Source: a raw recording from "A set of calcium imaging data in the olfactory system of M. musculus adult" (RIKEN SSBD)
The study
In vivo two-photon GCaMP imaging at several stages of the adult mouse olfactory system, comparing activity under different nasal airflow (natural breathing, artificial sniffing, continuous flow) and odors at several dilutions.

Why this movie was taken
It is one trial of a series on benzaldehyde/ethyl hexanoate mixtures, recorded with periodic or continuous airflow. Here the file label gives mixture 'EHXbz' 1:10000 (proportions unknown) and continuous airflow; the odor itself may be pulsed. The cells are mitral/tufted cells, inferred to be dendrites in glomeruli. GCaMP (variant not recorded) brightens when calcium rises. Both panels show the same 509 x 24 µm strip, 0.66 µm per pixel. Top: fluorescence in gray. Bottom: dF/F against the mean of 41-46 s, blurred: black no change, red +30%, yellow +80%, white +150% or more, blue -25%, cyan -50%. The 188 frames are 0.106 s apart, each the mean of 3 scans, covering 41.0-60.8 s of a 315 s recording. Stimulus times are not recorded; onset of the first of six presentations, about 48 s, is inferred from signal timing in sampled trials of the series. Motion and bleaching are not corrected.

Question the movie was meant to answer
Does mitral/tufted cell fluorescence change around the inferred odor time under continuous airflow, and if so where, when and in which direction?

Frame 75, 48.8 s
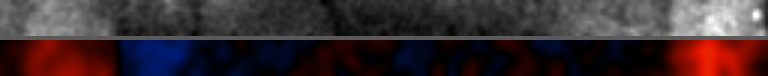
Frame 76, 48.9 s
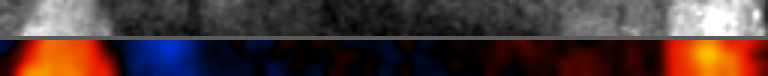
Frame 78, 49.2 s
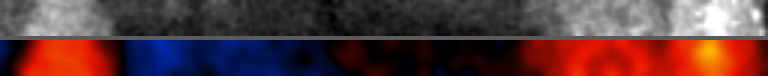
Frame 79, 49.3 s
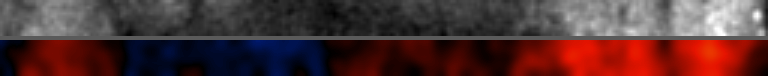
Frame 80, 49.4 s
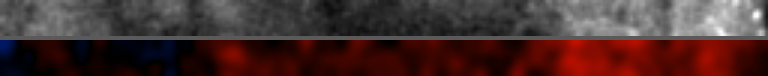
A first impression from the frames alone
A neighboring glomerulus-sized territory runs opposite to the bursts and then overshoots. This territory is about 50 µm wide and sharply bordered. It dims by about 10-13% during burst 1, returns to baseline at 49.4 s, dims again from 49.5 s through burst 2, then rises to about +8% at 50.1 s and stays slightly raised to 50.7 s. Repetition and borders argue against noise and sideways motion. Known options are lateral inhibition and lost tonic sensory input. The overshoot suggests rebound or returning drive, which is inference.

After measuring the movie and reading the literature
Odor briefly quiets one glomerulus beside an excited one
In a mouse's olfactory bulb, one patch about 45 µm wide, probably a single glomerulus, dimmed twice as an odor made its neighbor flash twice, in 3 of 3 recordings of the same field; whether it was actively inhibited or lost its normal input was not tested.

What is untested comes first. No sensory input or glutamate was imaged, no receptor was blocked, and no air-only or single-odor trial was available. The dip is seen; its cause is not.

One patch about 45 µm wide, probably a single glomerulus, loses fluorescence twice while units at both ends of the strip flash twice. The first reader's numbers hold up: -12.7% at 49.05 s, -0.5% at 49.37 s, -10.7% at 49.58 s, +7.7% at 50.11 s, against a baseline SD of 2.1%. Across three movies of this one field, 6 of 6 expected dips occur. Outside the event no frame passes -8% in the two continuous-flow movies, nor in the periodic one once its sniff rhythm is removed. Lateral motion, clipping, repeated frames and undershoot find no support; depth motion was not measured directly. Averaging three scans and blurring could soften such a dip but not invert it.

The periodic-airflow movie is the most informative. There the patch follows each 0.599 s sniff with an amplitude of 16.6%. During odor it falls 22-29% below that rhythm. The air itself has not stopped, because the middle territory, which follows sniffs more strongly, keeps its swing (38.5 and 39.0 against 42.6). Under continuous flow the rhythm is absent, yet the baseline still falls. So odor reduces ongoing activity in this glomerulus. That the activity is mechanosensory, and that input rather than inhibition changes, is inference (about 50%).

Inhibition remains a serious rival. I first read a weak correlation in the periodic movie (-0.24) as evidence against the neighbor. That was a confound: with the rhythm removed it is -0.85, so anti-correlation with the neighbor holds in 3 of 3 movies. It holds equally for the far unit (-0.87, -0.91, -0.74), so it does not single out the neighbor. The dip does not clearly lag either unit, but the intervals include zero and span about a frame.

The overshoot is the weak part. The rise exceeds other windows, marginally in the periodic movie, and survives subtraction of the dim middle area in 1 of 3. That area has its own late response, so the subtraction settles little, and rebound is neither shown nor excluded.

The probable source paper, Iwata et al. 2017, could not be read. The phenomenon itself is known. The nearest paper opened, PMC8059884, shows suppressed mitral/tufted calcium nearly always accompanied by reduced glutamate. Airflow-driven baselines that allow graded decreases are also described (PMC13116878). At most, the rhythmic-versus-continuous comparison in one glomerulus is left as new.

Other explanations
1. Inhibition of the mitral/tufted cells by other glomeruli or by global normalization, about 25%. For: anti-correlation with units at both ends in 3 of 3. Against: confined to one territory while the middle one keeps its rhythm. Not excluded.
2. Inhibition specifically from the adjacent left unit, about 15%. For: anti-correlated in 3 of 3 movies. My earlier -0.24 for _8 was caused by the sniff rhythm; after removing it the value is -0.85. Against: the far right unit is as strongly anti-correlated in 3 of 3, and the ratio of dip to left peak varies (-0.23, -0.37, -0.11 in _7, _8, _5), although odor and baseline differ between trials.
3. Motion, focus, undershoot, scaling or processing, about 4%. Against: same anatomy in 3 trials, stable bright spot, no scaling with neighbor brightness, patch-specific sniff phase.
4. Overshoot as rebound: untested and weakly supported. It survives subtraction in 1 of 3, but the dim middle area used has its own late odor response (about +24% in _8), so this subtraction is not a clean haze correction and cannot rule rebound out either.

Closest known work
Nearest opened: PMC8059884 (passages read). Same: odor suppresses mitral/tufted calcium in individual glomeruli, nearly always with reduced glutamate signal and little evidence for lateral inhibition. Differs: glutamate imaged directly; no continuous-flow comparison seen in the passages read. What is left as new here is at most the comparison of one glomerulus under rhythmic and continuous air, which the unread source paper may contain.
- PMC6597857 (passages read): odor-evoked inhalation-linked suppression in single mitral/tufted cells; detection depends on baseline activity. Differs: single cells, 0.25 Hz inhalation.
- PMC13116878 (passages read): glomerulus-specific baseline partly driven by airflow, allowing graded decreases to odor. Differs: awake, slow basal map.
- PMC7335155 (passages read): antagonism of odor mixtures in sensory neurons; inhibitory responses in glomeruli. Differs: sensory axons.
- PMC7378796 (passages read): sniff-locked calcium; no such suppression seen in the passages read.
- PMC6474342 (Economo 2016) and PMC7443284 (Xu 2020): attempted, not in the open collection.
- PMC11908152: search abstract only.

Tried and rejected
- Own argument withdrawn: the weak -0.24 correlation in _8 was a sniff-rhythm confound; the corrected value is -0.85.
- Own argument narrowed: the dim middle area is not a pure haze reference, because it responds late to odor.
- Dip leading the burst: one-frame-early lag correlation is higher than zero lag in _5 (left -0.77 against -0.72) but not in _7 (-0.69 against -0.80) or _8 (-0.81 against -0.87); bootstrap intervals include zero. Not claimed.
- Lateral motion, clipping, repeated frames and undershoot: no support.
- First decoding overstated the dip at 15.6%; corrected. Upper-panel percentages look exaggerated by black-level subtraction and were not used.
- Fixed-sniff-period amplitude under continuous flow is small; a free scan from 0.3 to 1.0 s found at most 0.8%.
- Could processing have made it? Three-scan averaging and 4 µm blur cannot create an opposite-signed dip 45 µm wide, but averaging limits timing. The reference at 41-46 s and uncorrected drift can shift levels by 1-2% (the late mean is -2.05%), which matters for the overshoot, not the dip. The excerpt holds one of six presentations.

